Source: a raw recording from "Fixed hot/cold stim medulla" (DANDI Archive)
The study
The authors image live larval zebrafish by two-photon microscopy while the water flowing past them is warmed and cooled, to ask how neurons of the medulla (hindbrain) represent hot and cold.

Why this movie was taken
It is one of many; optical planes were recorded one after another, each during its own run of the same temperature sequence. This is plane index 19 of fish 94 (5 days old, nac -/-; Elavl3-H2B:GCaMP6s), aimed at the medulla; neighbouring regions may be included. The calcium indicator sits in neuronal nuclei: each small spot is a nucleus, brighter when its neuron is active. One grey panel, 171 frames, each a 6.3 s average, 0-1068 s; 0.893 µm pixels. Approximate temperatures: 24.6 °C to 33 s; cooling to 19.3 by 82 s; 24.5 by 108 s; 29.4 by 166 s; 28.3 by 198 s; 32.6 by 228 s; 31.1 by 325 s; 18.8 by 420 s, held to 500 s; 24.4 by 546 s, held to 629 s; 31.3 by 664 s, held to 734 s; 25.6 by 811 s; 24.3 by 870 s; 18.8 by 930 s, held to 974 s; 27.7 by 1011 s; 25.1 by 1054 s; 28.2 at the end. Smoothed, fixed contrast; motion and bleaching uncorrected. Averaging hides fast events; speckle is photon noise; focus may drift; orientation may be rotated or mirrored.

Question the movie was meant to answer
Does nuclear calcium fluorescence in this plane change with water temperature, and if so, where and when?

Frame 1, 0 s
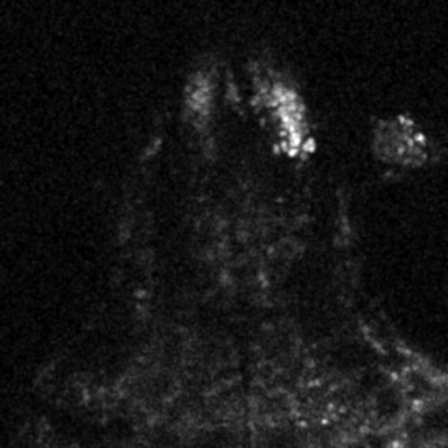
This plane cuts through the brain of a live 5-day-old zebrafish larva, in or near the medulla. Peripheral thermosensory neurons, including those of the trigeminal ganglia, are known from other work to carry warming and cooling signals into the hindbrain, where circuits transform them to guide swimming. The medulla's neurons could follow absolute temperature, its rate of change, or only heating or cooling. Here, GCaMP6s fixed to histones reports calcium that reaches each neuron's nucleus. Because this signal rises and decays over seconds, it should reveal sustained responses better than brief spikes.

The fish is now at its 24.6 °C baseline, before the first cooling. The brain narrows caudally, toward the spinal cord; a dorsal plane of the same fish has the fourth ventricle and cerebellum at the broad end. Densely packed neurons in the caudal medulla form two curved bands flanking the midline, one much brighter than its partner. A compact cluster of nuclei outside the brain on that side is probably a cranial sensory ganglion. Its caudal place, behind the probable ear region, suits a glossopharyngeal, vagal or posterior lateral-line ganglion better than the trigeminal, so it may not test the main facial thermosensory input. Neurons in the broad rostral tissue are mostly dim. The ganglion's missing counterpart suggests that a tilted plane contributes to the left-right imbalance, although expression or resting calcium could also differ. Only changes from this baseline, repeated with temperature, can show tuning.

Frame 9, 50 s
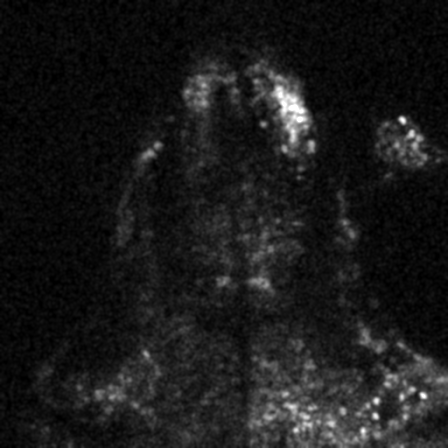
Neurons in the broad rostral tissue on the ganglion side are becoming more active as the water cools through roughly 23 °C. They brightened modestly before cooling, probably from spontaneous activity, a response to scan onset or a slow change of focus, but levelled off between 19 and 38 s. A second, steeper rise begins at 44-50 s, with the ramp under way, and takes this tissue to nearly twice its starting brightness. Tissue across the midline gains much less. The timing of the second rise favours cold input. A paired group of neurons beside the midline more than doubles on the ganglion side between 44 and 50 s. It is a better candidate for a cooling response because both sides change together, although a swim command or brief movement could do the same.

Nuclei at the end of the bright band faded within the first 6-13 s, and one isolated nucleus inside it brightened before cooling and has since dimmed. Neither follows temperature. The ganglion shows no clear sustained rise. Tuning needs a repeat at the later cooling steps.

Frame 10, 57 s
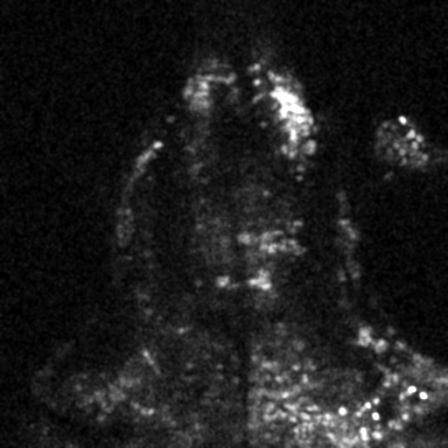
Neurons beside the midline and in a patch just caudal to them appear to be recruited as the water cools through roughly 22 °C. The paired midline group, already rising at 50 s, is brighter again on both sides, which weakens the idea of a one-frame flicker. The patch caudal to it, almost entirely on the ganglion side, goes from faint to distinct nuclei within a single 6 s frame, doubling in brightness, and two small clusters at the lateral edge brighten too. Shared cold drive, or a swim-related command triggered by cooling, could produce such a rise.

A small shift of the brain through the focal plane is a serious alternative: nuclei look crisper in several places, and the pattern at the inner end of the bright band has changed, with some nuclei appearing there. The ganglion keeps much the same pattern and is only about a tenth brighter than at baseline, so it gives little sign of a matching sensory rise. A drop on rewarming would favour cold-driven activity; persistence would favour a shift.

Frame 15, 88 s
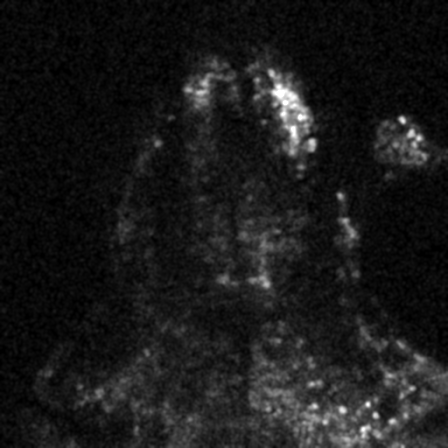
Cooling is holding the midline neurons active down to the 19.3 °C minimum. The midline pair and the patch caudal to it are bright at 63 s and again at 75-82 s, with the same nuclei in the same places, so the recruitment seen at 57 s lasts through most of the ramp. It is interrupted at 69 s, when the pair, the patch and the lateral-edge clusters dim by up to nearly half for one frame while the water is still cooling.

That dip is probably partly movement through focus. In the broad rostral tissue different nuclei appear at 69 s and the earlier pattern then returns, which suits a brief depth excursion better than slow nuclear calcium decay. Struggling or attempted swims could cause it, perhaps provoked by cold, but no movement is directly resolved. It says little about tuning.

The ganglion does not share the dip. Its mean signal climbs steadily to about a third above baseline by 75-82 s, with one inner cell flaring at 69 s. This could be a slow cold response or a change of depth. The pair falls by almost half at 88 s, as rewarming begins, and the ganglion also eases, as loss of cold drive predicts. The strand of cells on its side is bright at its caudal tip and merits following.

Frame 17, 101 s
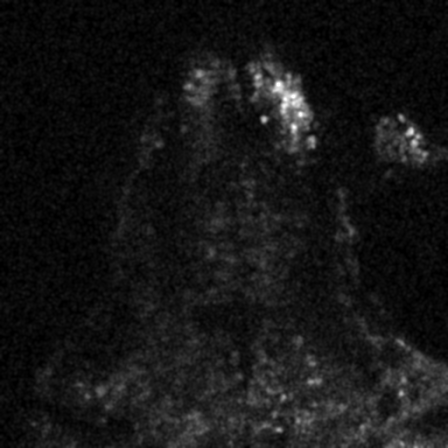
Activity that depended on cold may be subsiding as the water rewarms to roughly 23 °C, but the plane is also changing, so the two cannot yet be separated. The midline pair fades over two frames to its starting brightness or below, the strand on the ganglion side loses its bright caudal tip, and many bright nuclei in the broad rostral tissue disappear. The ganglion's mean signal falls by nearly a third from its cold peak, in step with the hindbrain. Loss of cold drive, with nuclear calcium clearing over seconds, would produce this. However, the brain has slid about 2 µm caudally, the bright band shows different nuclei at its inner end while its tail fades, and the ganglion's inner cells dim while its edge stays bright, as expected if depth also shifted. Temperature could itself move the tissue by expanding or contracting the mount.

One isolated neuron beside the bright band does the opposite, brightening steadily from 88 to 101 s. If this is the one noted at 50 s, I dismissed it too early: it was bright before cooling too, so it may be cold-suppressed or warming-activated, or simply back in focus. Warming toward 29 °C will test this.

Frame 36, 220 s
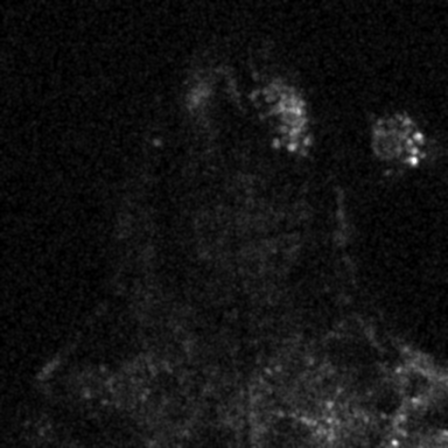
Warming transiently recruits a cluster of rostral hindbrain neurons beside the midline on the ganglion side. A handful of nuclei, dark at 24.6 °C, light up from about 27-28 °C, peak at 163-170 s near 29 °C, and fade almost completely by 195 s when the water eases to 28.4 °C. The same nuclei return at 207-220 s as it climbs from 30 to 32 °C. Two responses from the same cells suggest a signal for heating, or for crossing into warmth, that adapts quickly.

The brain also slides caudally by up to 4 µm with each warming, and depth probably changes with it: the bright band's inner end dims, nuclei appear at its tail and a lone nucleus emerges across the midline, partly reversing between the two warmings. Movement could therefore contribute, but a similar slide during rewarming to 24.5 °C left the cluster dark.

The isolated neuron beside the band fades by 138 s, vanishes at 163 s, returns weaker at 182-201 s and vanishes again, so I no longer think it is warming-activated; it is heat-suppressed or, more likely, moving out of focus. The ganglion's mean signal rises by about a fifth on the first warming, with several outer nuclei bright through the partial reversal, making them candidates for warm-responsive sensory neurons. Reversal on cooling must test both.

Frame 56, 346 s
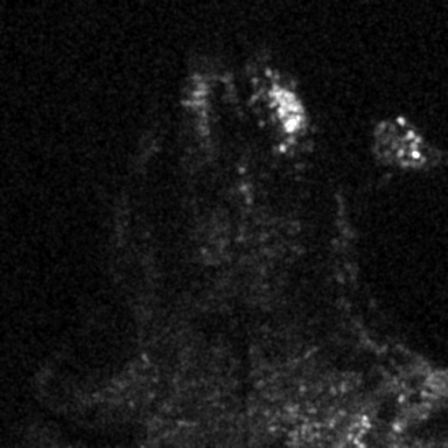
Neurons in both curved bands are responding to the start of cooling. Through the hot hold the bright band dims slightly, then begins to climb at 327 s, as soon as the water starts to cool from about 31 °C, and has doubled by 346 s near 28 °C. The opposite band rises with it, and a short row of midline neurons, only faint before, becomes distinct. A response while still warm points to falling temperature, or relief from heat, rather than absolute cold. The rostral warming cluster did the reverse: it faded within about 40 s of 220 s while the water stayed near 32 °C, so it adapts instead of reporting heat.

Movement could also explain part of this. The brain starts sliding rostrally with the cooling, by about 2 µm at 346 s, and the lone nucleus across the midline, visible through most of the hot period, dims out. The slide is gradual, which suits contraction of tissue or mount better than a struggle.

The ganglion's mean signal also rises by about a quarter, and cells near its caudal edge stand out at 346 s. This weakens the case for specifically warm-responsive sensory neurons there. Whether the band's activity fades or persists as cooling continues is the next test.

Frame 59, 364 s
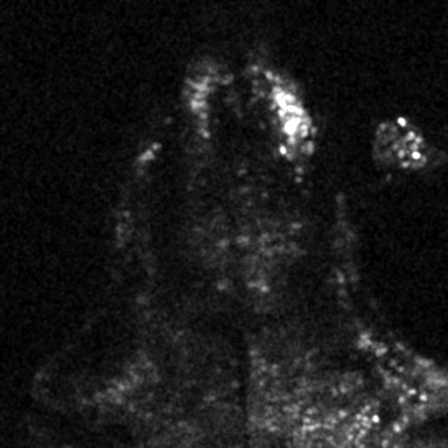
The fall in temperature may now be driving more hindbrain neurons, but the plane also seems to be sliding through the brain as it cools. Both curved bands keep brightening as the water drops to roughly 26 °C, so the 346 s rise was not just a brief struggle. The brighter band gains nuclei at its tail. A small cluster on the opposite lateral edge builds over three frames, and neurons on both sides of the midline become distinct at 358-364 s. They are the pair seen during the first cooling, repeating while still warmer than baseline, which favours sensitivity to falling temperature over absolute cold.

The midline row that appeared at 346 s has nearly gone by 364 s, so I no longer count it as a sustained cooling response. Its loss as nuclei sharpen elsewhere fits a gradual depth shift, probably as tissue or mount contracts. The ganglion's mean signal is now about 40% above its level in heat, further weakening the case for warm-responsive sensory neurons and raising a parallel response to cooling, although it too may be changing depth.

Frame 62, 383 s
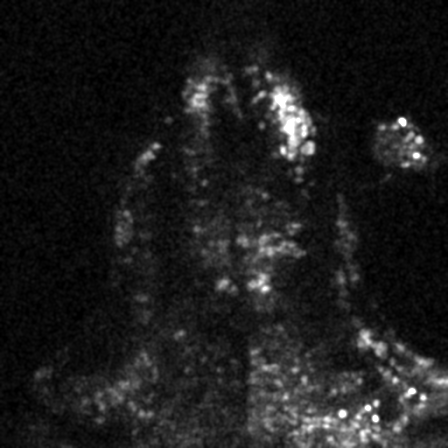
Cooling now looks more likely to be recruiting the midline hindbrain neurons, because the sequence of the first cooling repeats. The paired midline group brightens frame by frame on both sides. The patch just caudal to it, mostly on the ganglion side, becomes distinct by 371 s and stays bright as the water falls from about 26 to 24 °C. A graded, sustained rise suits accumulating nuclear calcium better than a twitch. In the first cooling these cells appeared near 22-23 °C; now they rise at or above baseline temperature, which favours falling temperature, or cooling relative to recent warmth, over a fixed cold threshold.

Several nuclei in the broad rostral tissue on the ganglion side also brighten progressively, while its outer strand changes less. Contraction could still be returning the same depth to focus: nuclei sharpen elsewhere, and some inner ganglion cells fade while its edge stays bright. The ganglion's mean signal nevertheless stays well above its level in heat, so sensory cells may be responding in parallel. The coming cold hold should separate the options: rate-driven activity should decay, whereas absolute-cold activity, or a depth shift, should persist.

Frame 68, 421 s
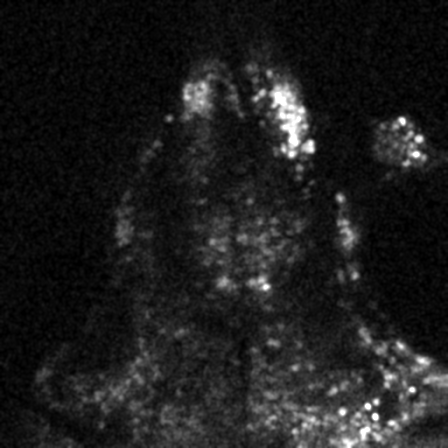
The neurons in this plane do not share one cold response: as the water falls from about 24 to 19 °C, some fade while others brighten. The patch caudal to the midline pair holds until 402 s, then loses its distinct nuclei by 415 s although cooling continues. The midline pair peaks at 396-402 s and has lost about a quarter by 421 s, but remains distinct. A steady rate signal should not separate these groups, but adaptation or tuning to a middling temperature range could.

The strand on the ganglion side brightens from 396 s, with a caudal-tip nucleus distinct from 402 s. That tip also stood out near the first cold minimum, so it is now the better candidate for activation by deeper cold. A lone nucleus across the midline, caudal to the lateral-edge pair, also appears by 402 s, as it did near 20-22 °C in the first cooling; it is not the one visible in heat, so it is a second candidate.

A depth shift remains a rival: the cluster where the ganglion-side strand meets the broad tissue shrinks and the opposite lateral strand fades. The ganglion stays near its cooling peak. At 383 s I treated the midline pair and patch as one response; their divergence weakens that.

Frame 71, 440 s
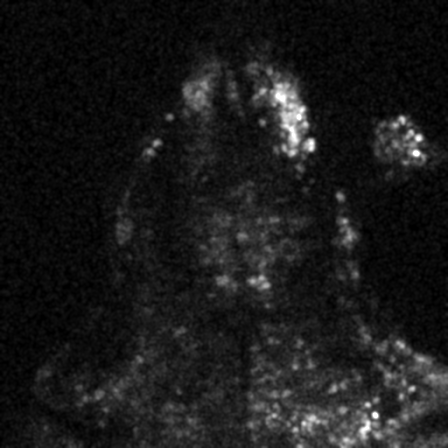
Cooling-driven activity may be subsiding in much of the medulla now that the water has stopped cooling and is held near 19 °C. The patch of neurons just caudal to the midline pair fades frame by frame on both sides until few nuclei stand out, and the opposite curved band and much of the broad tissue also dim. A graded loss over about 19 s suits nuclear calcium clearing after a falling-temperature signal ends, although adaptation to cold would look similar. The midline pair dims less and remains distinct, so it may carry a more sustained cold signal. The ganglion's mean signal stays near its cooling peak and only starts to ease.

Depth drift still competes, because the brain slides back by 1-2 µm as the ramp ends, even at steady temperature: inner ganglion cells sharpen, an isolated nucleus beside the bright band reappears, and two neurons on the opposite lateral edge become distinct while their neighbours fade. Those two could instead be cold-activated, although one sits where the heat-visible nucleus was. The ganglion-side strand and its caudal tip dim despite steady cold, weakening my 421 s suggestion of deeper-cold activation there. Whether the midline pair survives the whole hold, then falls on rewarming, is the next test.

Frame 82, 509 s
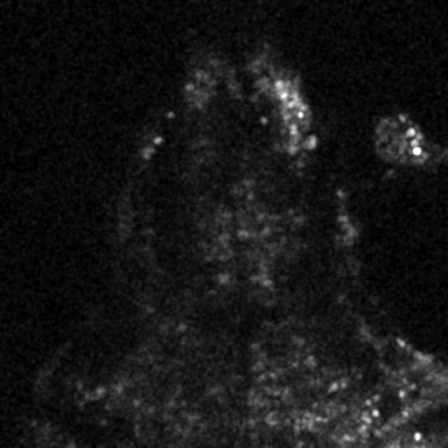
Activity in the medulla seems to be settling to a weaker level during the cold hold rather than ending with the cooling ramp. The midline pair stays distinct for nearly the whole hold near 19 °C, losing about a third of its brightness between 440 and 503 s. This argues against a purely rate-driven signal and suits a cold response that adapts slowly. The pair is weaker on both sides at 509 s, about 9 s into rewarming, but the water has warmed by only about 1 °C and the earlier slow fade may simply be continuing. The tissue caudal to it keeps a diffuse, low glow with a few midline nuclei, so its steep loss before 440 s has largely levelled off.

Both curved bands and the ganglion-side strand also dim, further weakening the deeper-cold idea for that strand. The ganglion's mean signal declines slowly over the hold, like the pair, though less steeply. Drift or bleaching could contribute, though not uniformly: one outer ganglion cell brightens while inner cells fade, and the isolated nucleus beside the band persists. That ganglion cell could be cold-activated, but outer cells there were also bright in heat. A faster fall of the midline pair with further warming would support cold drive.

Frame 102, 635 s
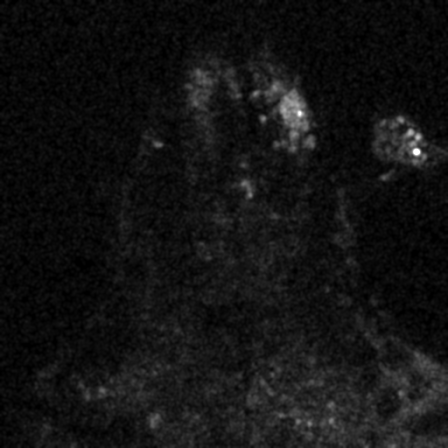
Rewarming is probably withdrawing a cold-related drive from the medulla. The midline pair, which faded only slowly during the cold hold, is much weaker by 528 s near 22 °C, indistinct by 553 s, and stays that way through the 24.4 °C hold. Many nuclei in the ganglion-side broad tissue, and the strand beside it, dim over the same period. Because the pair was bright at 24-26 °C during cooling, absolute temperature alone does not explain it; drive from falling temperature plus a slowly adapting cold component fits better.

A small midline cluster farther caudal does the opposite: it becomes distinct by 553 s and persists through the hold. It lies where the midline row appeared at 346 s. It could be released from cold suppression, or brought into focus as the brain slides about 4 µm caudally during the ramp, although it stays when most of that slide has relaxed. The isolated neuron beside the band brightens and dims repeatedly at steady temperature, so it is not simply tracking temperature. The ganglion's mean signal falls by about a quarter to 578 s and then partly recovers at steady temperature, while its brightest cell persists. By 635 s, as warming resumes, the band's nuclei blur into a more even patch, suggesting that the depth is shifting again.

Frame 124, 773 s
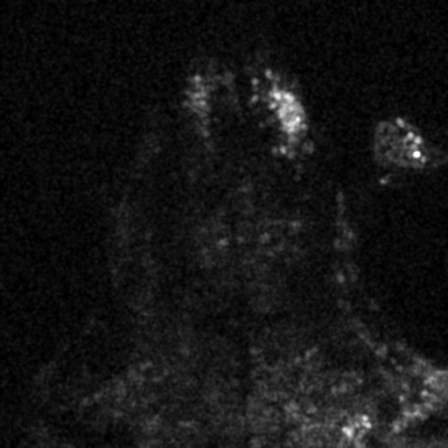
Warming and then cooling recruit different hindbrain neurons. As the water rises, the rostral cluster beside the midline that answered the first two warmings lights up again: the same nuclei brighten from 641 s, peak at 653 s near 29 °C and fade by about 690 s while it is held at 31 °C. A third repeat supports a transient heating response rather than one to sustained heat.

Cooling from heat then recruits neurons in both curved bands, repeating the response first seen at 346 s. The bands stay subdued through the hold and at 748 s, when the water has cooled only about 1 °C, then brighten together by 773 s near 28 °C. Scattered neurons on both sides of the midline rostral to them also become distinct, and a separate compact cluster in the ganglion-side broad tissue brightens. Recruitment while still warm favours a falling-temperature or relief-from-heat signal over absolute cold.

Focus remains a repeatable rival: the brain slides with each ramp, different nuclei sharpen at the bright band's inner end, and the lone nucleus across the midline disappears, as at 346 s. The caudal midline cluster vanishes by 660 s and has not returned, which argues against simple release from cold suppression. The ganglion's brightest cell recovers by 729 s, before cooling, and its mean gains less than a tenth by 773 s.

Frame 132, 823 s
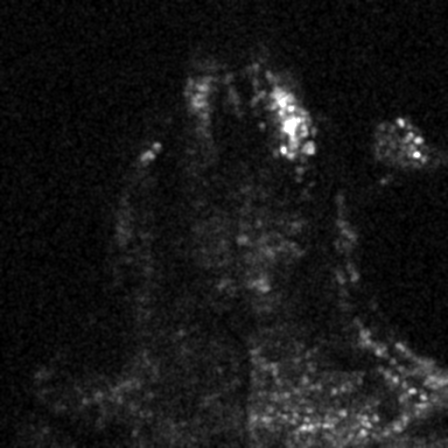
Neurons in the medulla are being recruited again as the water cools from about 28 to 25.5 °C, largely repeating the sequence of the previous cooling. The midline pair emerges by 792 s and strengthens by 817-823 s, now more on the ganglion side, and the patch caudal to it rises there too. A patch across the midline flares at 792 s and soon fades, so recruitment is not uniform. The ganglion-side strand brightens progressively, and nuclei spread through the broad tissue while its compact cluster dissolves.

Two neurons on the opposite lateral edge go from faint at 798 s to distinct at 804 s and stay on, as a cluster there did near 26 °C at 364 s. Return at a similar temperature supports a cooling response, but reproducible contraction would return the same depth too. One nucleus at the bright band's tail brightens in place, favouring activity there.

The ganglion's outer cells hold steady. Cooling has just slowed, so rate-driven activity should now fade.

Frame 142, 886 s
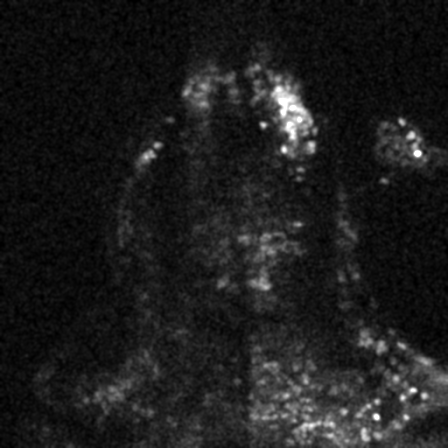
The midline hindbrain neurons are largely holding their cooling-related activity as cooling slows from about 25.5 to 24.3 °C. The pair is still strengthening at 842 s, then sags by about a fifth to 873 s, so only part of it fades as a rate signal should. It stays distinct on both sides, and nuclei in the patch caudal to it sharpen by 836-842 s and persist. Near 24.4 °C after rewarming, the same pair was indistinct. Activity therefore seems to depend on thermal history, probably cold relative to recent warmth with slow adaptation, although a mount that relaxes slowly could show the same hysteresis. Faster cooling toward 23 °C by 886 s only restores the pair to its 842 s level, while the rostral tissue on the ganglion side begins to gain.

The isolated neuron beside the bright band turns on between 842 and 854 s and stays on, as does one nucleus in the ganglion-side broad tissue. Both precede the steep ramp, so spontaneous activity or drift remains possible. The ganglion-side strand stays low and flat, giving no cold response yet; one outer ganglion cell stays bright while a neighbour fades. A small step in background from 880 s also appears outside the fish and is not neural.

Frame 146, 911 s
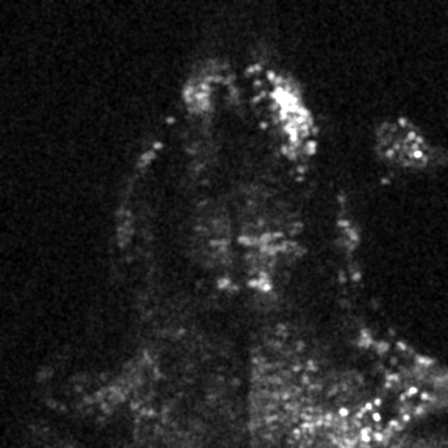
The steep cooling ramp is now adding to activity in the midline hindbrain neurons, a response that was not yet clear at 886 s. The midline pair brightens on both sides by 892-898 s, gaining about two-thirds, and stays strong as the water falls from roughly 23 to 20.5 °C apart from a one-frame dip at 905 s. The patch caudal to it rises and dips with it, and its weaker counterpart across the midline becomes distinct by 911 s. A boost on top of activity held through slow cooling suits neurons combining a sustained cold-history signal with sensitivity to fast or deeper cooling. The dip resembles the one at 69 s, at a similar temperature, and may again be a brief movement.

The ganglion-side strand also rises, its caudal tip faintly visible from 898 s, near the temperature where it appeared at 402 s. Cold activation there is possible; since it dimmed in the earlier hold, any response is probably transient.

The ganglion's mean signal rises by nearly a fifth during this ramp, and inner cells become distinct, as they did near 19 °C. They could be cold-activated, but focus may contribute: the isolated neuron beside the band fades and broad-tissue nuclei near the midline blur.

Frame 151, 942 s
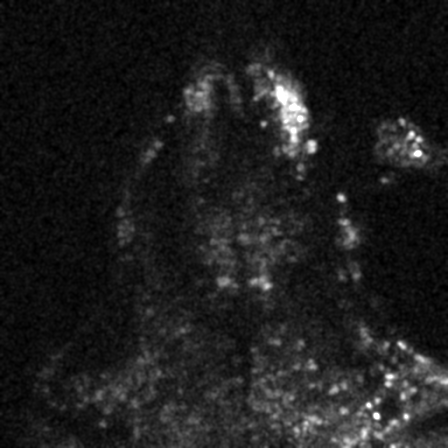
The medulla is losing part of its cooling-driven activity as the water reaches 18.8 °C and the ramp ends. The patch caudal to the midline pair and its counterpart across the midline stay bright through 924 s. Both fade in the 930 s frame and are a diffuse glow by 942 s, while the midline pair dims less and stays distinct. This repeats the split of the previous cold step and supports a falling-temperature signal in the patch beside a slowly adapting cold signal in the pair.

The fall begins almost as cooling stops, early for slow nuclear calcium clearance, and near the temperature of the previous loss. Tuning to milder cold, or a reproducible depth shift, therefore remains possible. A shift is hinted at by nuclei blurring at the bright band's inner end, the isolated neuron beside it sharpening again, and shrinkage of the cluster joining the strand to the broad tissue.

The strand's caudal-tip neuron brightens about threefold by 917-924 s and persists into the hold, making it a better cold candidate than the rest of the strand. The ganglion holds the raised level it reached during the ramp.

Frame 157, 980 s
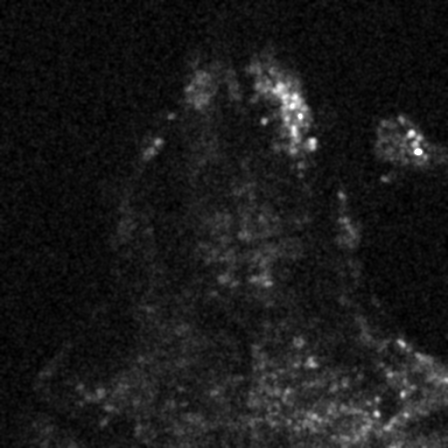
The cold-driven activity in the medulla is adapting slowly through the hold at 18.8 °C, much as in the earlier cold hold. The midline pair stays distinct on both sides to 974 s while losing brightness gradually, and the tissue caudal to it sinks to a low glow. This again favours a slowly adapting cold signal in the pair over a purely rate-driven one.

The extra dimming at 980 s comes only about 6 s into rewarming, below 20 °C, and includes the pair, strand and ganglion-side broad tissue. Withdrawal of cold drive could contribute, but the brain also shifts slightly caudally in that frame, so a change of depth is as likely.

The strand's caudal-tip neuron loses about half its brightness during steady cold, so my 942 s case for sustained cold activation there weakens; a transient response remains possible. Two neurons on the opposite lateral edge stay distinct as their neighbours fade, repeating the earlier hold through cold activation or the same focal shift. The ganglion's brightest outer cells persist and its mean eases by only about a tenth, a weaker decay than the pair's.

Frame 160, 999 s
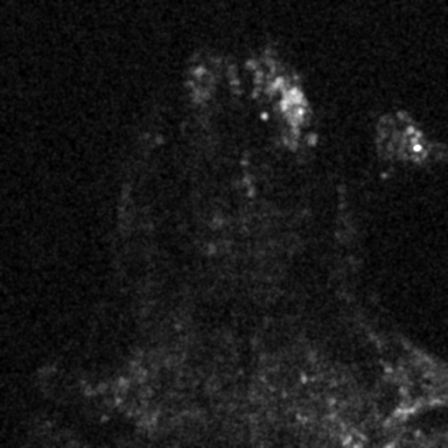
Rapid rewarming is probably withdrawing the drive that kept the midline neurons active through the cold. The midline pair, which faded only slowly during the hold, weakens by 986 s near 21 °C, is barely distinguishable by 993 s and is gone by 999 s near 24 °C. It was lost over a similar temperature range in the slower rewarming, and was visible near 25 °C during cooling, so thermal history again matters. The two opposite lateral-edge neurons fade in step, adding support for cold activation there, and the ganglion's mean signal eases back to its level before the ramp.

The small caudal midline cluster does the reverse, as it did at 553 s: faint at 993 s, distinct by 999 s. It could be driven by rewarming from cold, a narrower idea than the simple release from cold suppression I rejected at 773 s.

Thermal expansion remains a strong rival: the brain and ganglion slide caudally together by about 4 µm in 25 s, the bright band's tail blurs while nuclei sharpen in the opposite band, and different cells appear in the broad tissue. The ganglion's brightest cell persists.

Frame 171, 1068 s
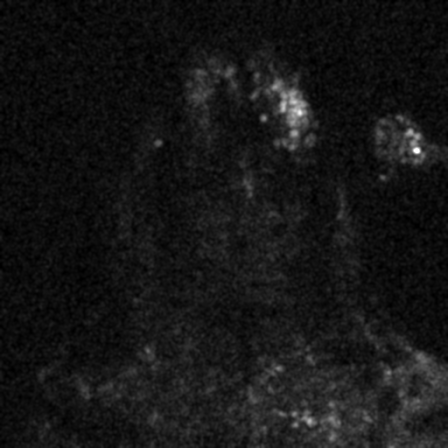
The midline hindbrain neurons stay quiet although the water cools gently from 27.7 to about 25.1 °C by 1055 s. A similar rate recruited the pair near 27 °C around 792 s, but that followed a long heat hold, whereas this cooling follows deep cold. Cooling relative to recent warmth therefore fits better than rate alone.

The rostral warming cluster is nearly silent when the water first returns to 28 °C from deep cold, but its nuclei brighten again at 1068 s on rewarming to 28.2 °C, a fourth repeat. It too may depend on recent temperature. The caudal midline cluster persists through the gentle cooling and weakens on rewarming at 1068 s, so my 999 s idea that rewarming drives it looks wrong.

Much else is probably thermal motion through focus. At 1030 s the bright band's tail dims as its inner nuclei sharpen, the lone nucleus across the midline disappears, and the ganglion's brightest cell fades; the ganglion as a whole dims slightly despite cooling. By 1068 s, warm again, these largely return to the 1024 s arrangement.

Fluorescence thus changes with temperature. The midline pair is the strongest cooling candidate and the rostral cluster the strongest warming one, but reproducible depth shifts leave their tuning unproven.

